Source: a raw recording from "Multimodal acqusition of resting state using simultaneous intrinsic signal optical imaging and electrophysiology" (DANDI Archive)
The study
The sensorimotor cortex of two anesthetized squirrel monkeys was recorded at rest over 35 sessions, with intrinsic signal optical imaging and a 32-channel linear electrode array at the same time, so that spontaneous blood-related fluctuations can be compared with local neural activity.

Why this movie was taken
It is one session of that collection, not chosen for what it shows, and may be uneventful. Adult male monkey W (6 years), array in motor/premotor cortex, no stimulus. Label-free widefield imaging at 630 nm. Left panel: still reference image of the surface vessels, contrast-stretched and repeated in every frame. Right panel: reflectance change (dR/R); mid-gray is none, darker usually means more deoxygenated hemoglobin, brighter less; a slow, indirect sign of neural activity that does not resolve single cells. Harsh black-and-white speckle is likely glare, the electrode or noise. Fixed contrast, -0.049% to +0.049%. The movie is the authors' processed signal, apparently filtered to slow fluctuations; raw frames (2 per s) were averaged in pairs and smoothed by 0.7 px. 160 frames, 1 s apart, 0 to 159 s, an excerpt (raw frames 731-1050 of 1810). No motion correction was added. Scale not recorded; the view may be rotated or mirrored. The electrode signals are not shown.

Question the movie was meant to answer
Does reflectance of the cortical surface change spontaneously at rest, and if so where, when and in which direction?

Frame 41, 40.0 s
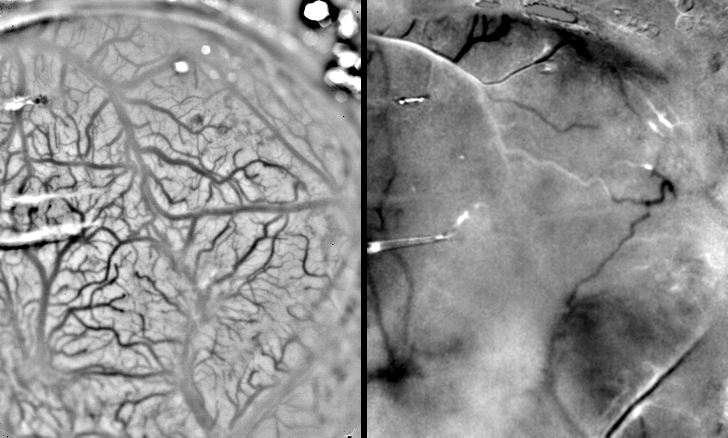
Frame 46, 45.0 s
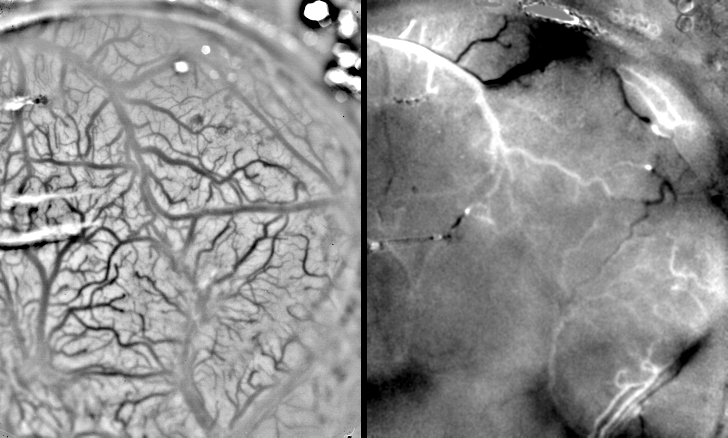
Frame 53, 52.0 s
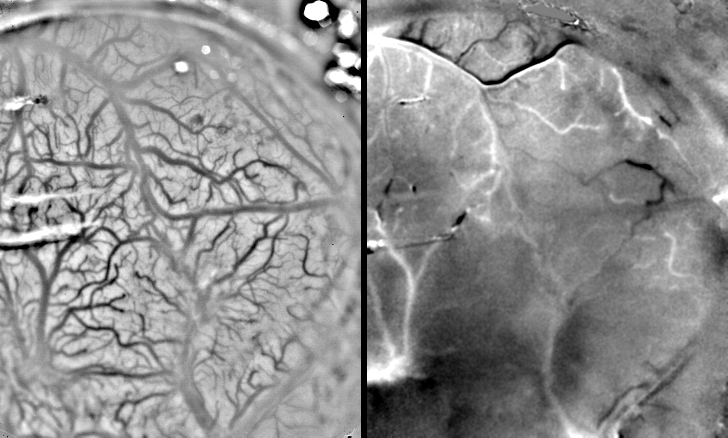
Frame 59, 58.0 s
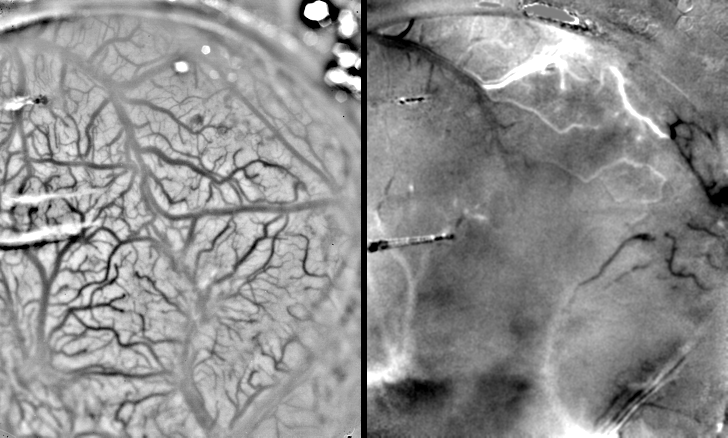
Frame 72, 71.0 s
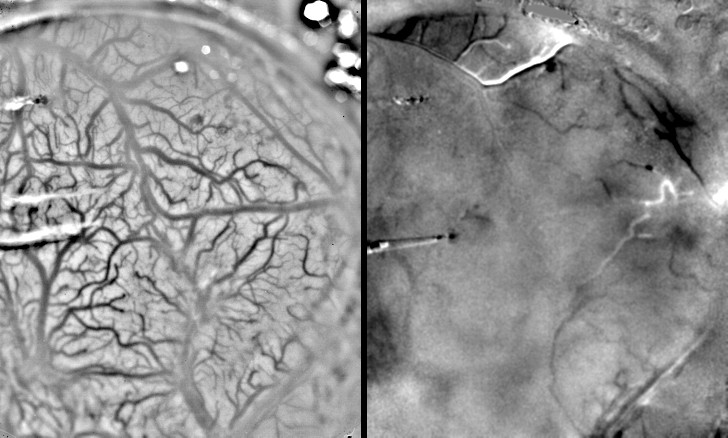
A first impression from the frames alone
A venous loop joins two drainage territories, and the boundary between bright and dark blood shifts along it. Seen: near 40 s the inner vein is bright toward the trunk while the loop's hook and the collecting vessel's upper course are dark as one line. Near 52 s the upper limb is dark while part of the lower limb is bright. Near 63 s loop and upper collecting vessel are bright together, near 71 s the hook and upper collecting vessel are bright while the upper limb is dark, and near 98 s all are dark. Inference: the loop may be an anastomosis whose outflow divide moves, so blood could leave by either route. The background does not mention this. Flow was not measured.

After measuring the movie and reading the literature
Vein loop on monkey cortex carries separate streams
In one resting monkey, a small loop of surface veins brightened and darkened in separate pieces whose borders stayed near the same spots, and in one limb two streams seemed to run side by side in both recordings where this could be measured; whether blood ever changes direction there was not shown.

Not shown: flow direction was never measured, and the one test for a venule switching sides failed in both movies (p=0.28 and 0.20). The reader's idea of a moving outflow divide is therefore open.

On the cortex of one resting monkey, a small vein ends in a closed loop linked, across a transverse vessel, to a second collecting vein. The first reader's five snapshots match fully in three cases and partly in two: at frame 64 part of the upper limb is neutral, and at frame 99 part of the lower limb is not dark.

A space-time plot, the check the reader proposed, shows mostly pinned borders. The loop is made of short segments, each with its own slow rhythm. The clearest border, near (285,168), is present in 149 of 160 frames with an interquartile range of 4 px. Three lower-limb nodes recur in 3 of 3 aligned movies, this one included; two more recur in 2, because the third places them at the frame edge. One border drifted about 7 px and back. Tributary mouths are a natural cause of fixed nodes, but that is inferred.

The best evidence for a connection is in the hook, in 2 of 2 movies where it could be measured. Its inner side follows the upper limb and its outer side the tail tributary. The difference tracks that between the two sources (r=0.62 and 0.81), above shifted controls, and survives motion correction. Light spilling from the nearby tail is unlikely, since its weight falls toward the tail. Hook and collector covary (r=0.86 and 0.83). I infer unmixed streams joining at the apex.

Results against: in rec_16217867 the two sides of the main node are similar (U2-U3 r=0.79) and rarely opposite (10 of 104 frames, against 31 of 78 here). Vessel lags disagree between movies. The poorly aligned rec_16217870 gives a negative upper limb-hook correlation.

Data handling: averaging to 1 s and filtering below about 0.1 Hz set the time scale and would smear fast border movement, but act pixel by pixel in time and should not create fixed spatial steps. Surface projection could make crossing vessels look joined, most of all at the transverse vessel. The excerpt is 320 of 1810 raw frames, so rarer events are missed. One wavelength cannot separate oxygenation from volume.

Nearest opened paper: PMC12715225, slow venous haemoglobin change in rats. What is left as new is one loop in one animal. Line scans or speckle imaging at the main node would decide.

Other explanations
(a) Moving or reversing flow divide: for, the upper limb goes from bright to dark in frames 46-49 and joins the dark hook, and the L46 border drifts and returns. Against, most borders stay near nodes, and switching of the north tributary failed its null test in 2 of 2 movies (p=0.28, 0.20). A venule changing its own colour looks the same. About 0.15-0.2.
(b) Vessels that only cross or abut: an oblique gap shows at U50 in some frames and the collector link is hidden by the transverse vessel. Against, the hook carries both colours and covaries with the collector. About 0.1 for the whole loop, 0.15 for the U50 gap.
(c) Motion: predicted side-to-side SD is 0.15 and 1.13 against measured 7.2 and 14.5. About 0.03 as main cause.
(d) Light spilling from the tail T, which runs near the hook: would mimic an outer-side T signal. Against, the T weight falls further toward T (5.6 at +2, 1.9 at +3, -0.5 at +4 in main; 11.8, 6.7, 1.3 in rec_16217867). About 0.07. A matched control on another parallel vein pair was not run.
(e) Diameter or volume rather than oxygenation: not separable at one wavelength. About 0.1 as main cause.

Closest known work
Nearest opened: PMC12715225 (passages on veins only), spontaneous 0.1 Hz vasomotion in anesthetised rats, with Hbr aligned to draining veins. Same: slow spontaneous haemoglobin change in cortical veins. Different: spectroscopic and territory-wide; the passages returned show no loop, segment borders or parallel streams. Left as new: only the display of one primate venous loop with segment-specific colours and apparent parallel streams.
PMC8298457 (opened at passages): pulsatile flow in choroidal veins joined by anastomoses at a watershed. Same: anastomosis between venous territories. Different: eye, dye angiography, disease.
PMC4332216 (opened at passages): pial venous remodelling and venule velocity in young mice. Same: flow in single pial venules. Different: development; no loop or direction change in the passages returned.
Not opened, abstracts only: PMC12361817, flowmotion in awake mice, arterial origin; PMC5622169, slow flow oscillations in rat pial venules.
Established knowledge, not found in a paper here: pial veins anastomose, and blood streams can stay unmixed below a venous confluence.

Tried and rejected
First path tracing missed the ridge and was replaced. Lag along vessels for flow direction: collector slopes -0.66, +1.70, +0.69, +0.75 and inner-vein slopes +0.06, -0.13, +0.03, -1.03 s/100 px, not consistent; the -0.66 is against downward flow. Lower-limb segments switching between neighbours: agreement 0.60-0.97, p from 0.000 to 0.313, mixed. North-tributary switching looked convincing but failed phase-randomised nulls, p=0.28 and 0.20. rec_16217870 numbers set aside for poor alignment, which also sets aside values that disagree. A step at L91 is where two traced paths are joined, not a vessel border. Not run: better alignment of rec_16217870, a control vein pair for spill, all 1810 raw frames. Not possible: laser speckle or line scans.

